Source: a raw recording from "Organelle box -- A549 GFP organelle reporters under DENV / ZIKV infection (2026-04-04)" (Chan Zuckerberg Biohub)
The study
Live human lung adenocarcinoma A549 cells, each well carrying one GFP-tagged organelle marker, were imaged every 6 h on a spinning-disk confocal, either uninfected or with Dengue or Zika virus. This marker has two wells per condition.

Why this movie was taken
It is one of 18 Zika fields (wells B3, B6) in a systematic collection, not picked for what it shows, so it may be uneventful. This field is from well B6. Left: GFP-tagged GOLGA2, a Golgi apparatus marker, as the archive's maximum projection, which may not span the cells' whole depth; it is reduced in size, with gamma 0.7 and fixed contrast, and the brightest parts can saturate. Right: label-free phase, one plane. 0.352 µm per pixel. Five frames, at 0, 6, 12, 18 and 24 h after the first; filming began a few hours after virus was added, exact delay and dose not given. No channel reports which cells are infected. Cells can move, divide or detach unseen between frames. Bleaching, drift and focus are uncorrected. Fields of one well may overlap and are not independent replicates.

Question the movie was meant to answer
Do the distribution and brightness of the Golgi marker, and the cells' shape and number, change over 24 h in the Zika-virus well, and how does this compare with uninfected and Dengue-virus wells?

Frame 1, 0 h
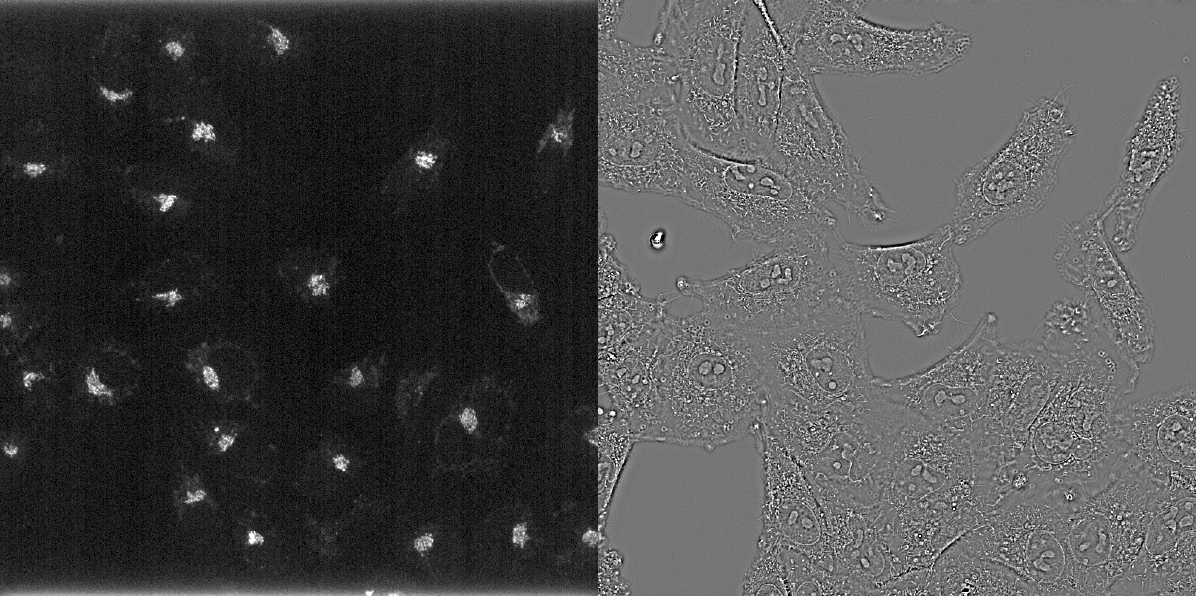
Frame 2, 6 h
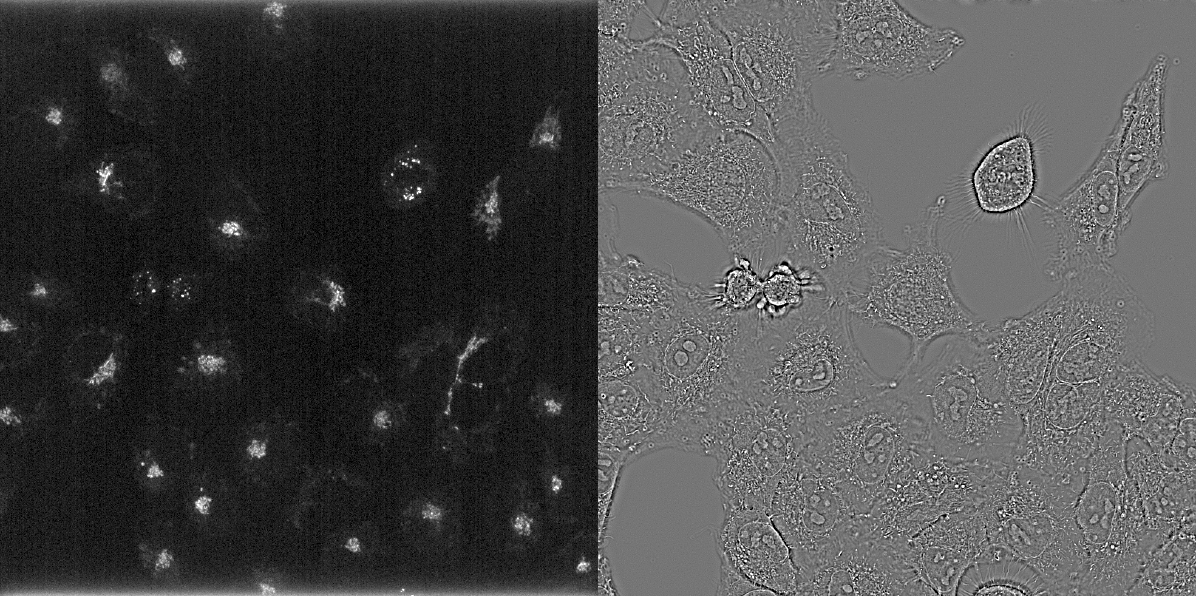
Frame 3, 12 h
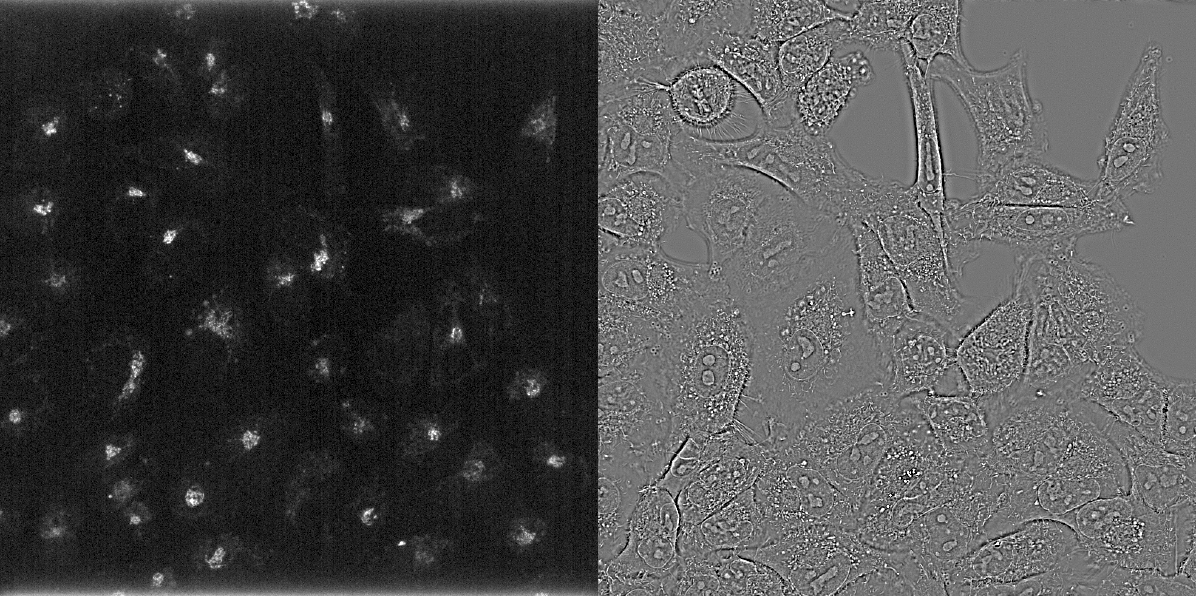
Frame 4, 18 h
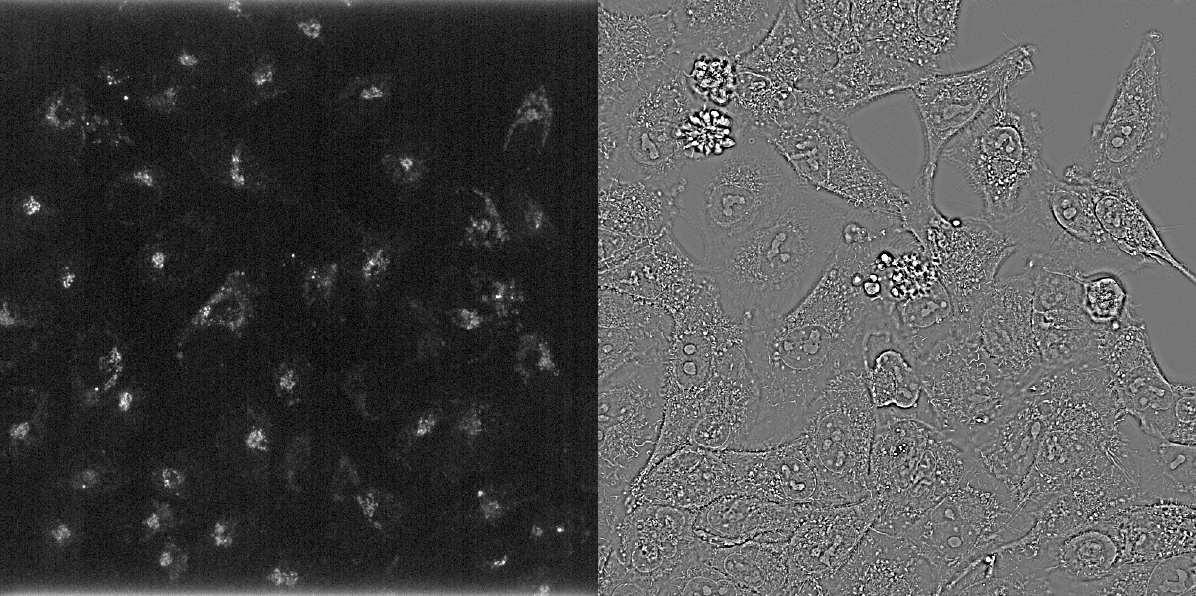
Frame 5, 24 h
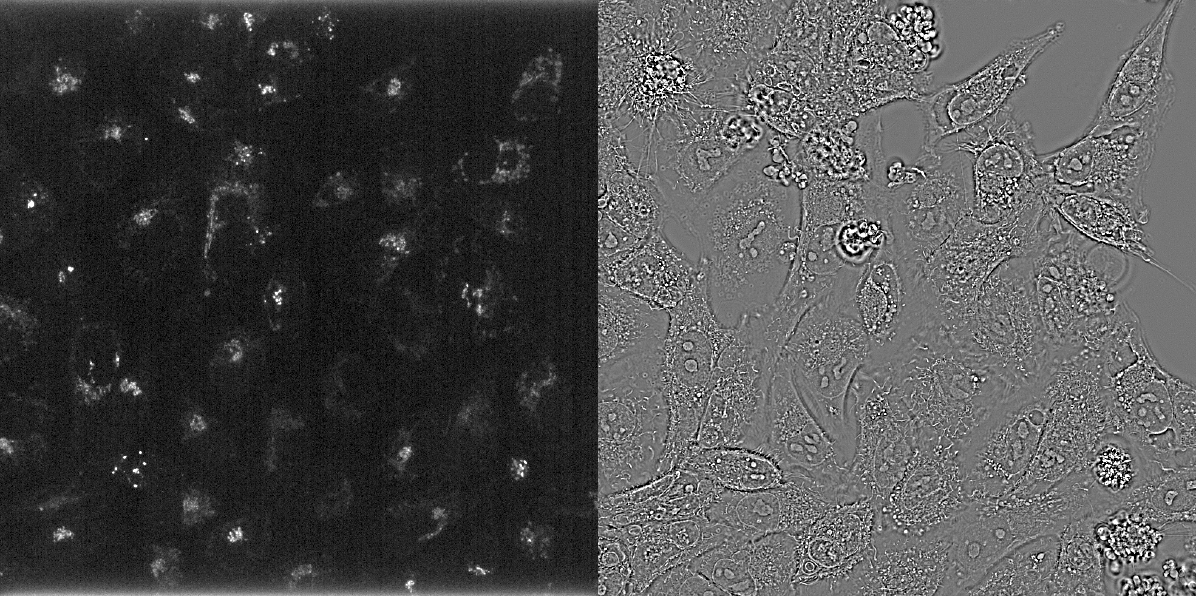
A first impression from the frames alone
One apparently undivided cell may show compact, then loose, then arched Golgi, with dim round bodies as a natural tag. Seen: at 0 and 6 h a mid-field cell has a compact GOLGA2 cluster with several dim, smooth, round bodies beside it. At 12 h a loose Golgi near that place has similar bodies. At 18 h separate elements enclose a granular zone, and a dim round body lies at the end of the tail. At 24 h there is an arch with a long straight strand, again ending near a dim round body. Inference: if this is one cell, it gives an ordered path from ribbon to arch over about 12 h without a visible division or collapse, which snapshots of different cells cannot give. The round bodies could be autofluorescent lysosomes, endolysosomes holding tagged protein, or detached Golgi. The earlier notes mention satellite spots but do not use them to link the frames.

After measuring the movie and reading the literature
One cell's Golgi opens around a smooth patch
In one cell followed in a Zika-virus culture, the Golgi went from a tight clump to a loose cluster and then an open frame beside a smooth patch next to the nucleus; that it is the same cell in the last frame is likely but not proven.

No channel here reports virus, ER or centrosome, so what caused this change is untested. What follows rests on one cell.

In that cell the Golgi changes as the first reader described. At 0 and 6 h GOLGA2 forms a compact clump beside the nucleus; at 12 h it is loose, at 18 h a triangular frame, at 24 h an arch with a long strand. Area rises from 62 to 156 µm² and radius of gyration from 3.0 to 9.1 µm. Summed projected signal is 142 at the start and 147 at the end, with a dip to 119 at 12 h. This does not prove that marker is conserved: a maximum projection under-counts a thick, compact Golgi, and a few pixels are clipped.

Identity is firm for three of four steps: to 18 h the nucleus moves little and keeps a round and a larger nucleolus. The last step is inferred. The cell must move 35 µm, and a dead body hides part of the nucleus. Nucleolar spots fit the arch cell, but fit a nearer nucleus equally well, and template search ranked the expected place only seventh. Golgi signal favours the arch cell, 146 against 52, with 143 at 18 h, though likely neighbour pairs vary by -16 to +29% and one possible pair by -46%. Neighbours moved the same way. I put identity through 24 h at about 0.8.

The round bodies are real and mostly lie on refractile granules, but they are not a unique tag: similar bodies occur in six of six movies, both uninfected wells included. That one body persists between frames is not shown.

At 18 and 24 h the Golgi borders a patch poor in GFP and granules. Thin lamella is equally smooth, so texture alone does not identify it, and its growth was not measured. Ring hits at 18 and 24 h are 12 per 100 and 12 per 93 Golgi in the two Zika fields of this well, but 3 per 78 in the second Zika well, against 4 per 92 and 1 per 105 uninfected and 4 per 91 Dengue. The excess is thus in one well, and some hits are duplicates or a dead cell.

The best explanation, at about 0.65, is Golgi spread over a Zika replication compartment. Stretching, Golgi stress and early dying remain possible. The end state is published: in fixed Zika-infected astrocytoma cells GM130 disperses to the core and surface of a toroidal viroplasm. What is left as new is a probable live order of steps in one A549 cell: loosening first, opening later.

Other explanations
1. Different cells joined at 18-24 h (about 0.2). For: 35 µm jump, half-hidden nucleus, equally good three-spot fit elsewhere, template rank 7. Against: the alternative has about a third of the Golgi signal; neighbours moved the same way; nucleolar layout, patch and a body near the strand end recur. Even then, the compact-to-frame change by 18 h stands.
2. Stretching or migration without a replication compartment (about 0.2). For: the 24 h strand runs along the cell edge after a large move. Against: the frame is present at 18 h, when the nucleus had moved only about 11 px in 6 h.
3. Golgi stress or early dying (about 0.15). For: many dying cells nearby; Golgi dispersal is published for Zika. Against: the cell is flat at every frame and the elements border one patch.
4. Projection or display artefact. For the shape change, under 0.05: phase independently shows the patch. For constant total signal it is serious: a maximum projection under-counts a thick, compact Golgi, and 0 h pixels are clipped, so a real loss could look constant.
5. Round bodies are detached Golgi (about 0.15). Against: already present at 0 h while the Golgi is compact, and on refractile granules.

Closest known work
NEAREST: PMC8699624 (opened, passages). SNB19 cells with Zika: mature viroplasm in 79%, toroidal in 60% of infected cells at 24 h; all mature viroplasms associate with Golgi; GM130 changes from compact to more dispersed at surface and/or core (caption of Fig. 3g,g'). Same: marker and end arrangement; timing is compatible. Differs: fixed cells with viral stain, another line; the live imaging in the passages read is of a microtubule-tip marker. Left as new: a probable live order of steps in one A549 cell.
PMC13517270 (opened, passages): same GM130 arrangement; similar with NS3 alone; fixed.
PMC8648732 (opened, passages): GM-130 expansion or dispersal with Dengue and Zika; fixed.
PMC10754076 (opened, passages): live Zika ER clusters converging beside the nucleus in HeLa; ER, not Golgi.
PMC13288479 (abstract opening only): one-sided clustering of Zika vesicles in A549 and other cells. It is the nearest in cell type and was not opened, so a Golgi result there is not excluded.
PMC8435300 (abstract opening only): Golgi barely visible by electron microscopy in Zika-infected glioblastoma cells.

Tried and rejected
Global drift by cross-correlation: no usable peak (at most 0.12), so no registration. Free template search: weak for this changing nucleus, worked for stable neighbours. Three-nucleolus fit: not unique. First satellite detector gave no core with two or more satellites at 0 h although the target has them; replaced by one with a threshold below the target's bodies. Nuclear outline fitting gave implausible areas (98-234 µm² for one cell), discarded. Loose-box Golgi metrics included other bodies, replaced by hand masks. Conservation of GM130 was in the first draft and is narrowed: a maximum projection cannot test it. Patch growth was claimed in the first draft and is withdrawn as unmeasured. Zika specificity is not claimed: two wells per condition, and one Zika well is at control level. Not run: blind tracking of control cells, and statistics on ring counts, because fields of one well are not independent.

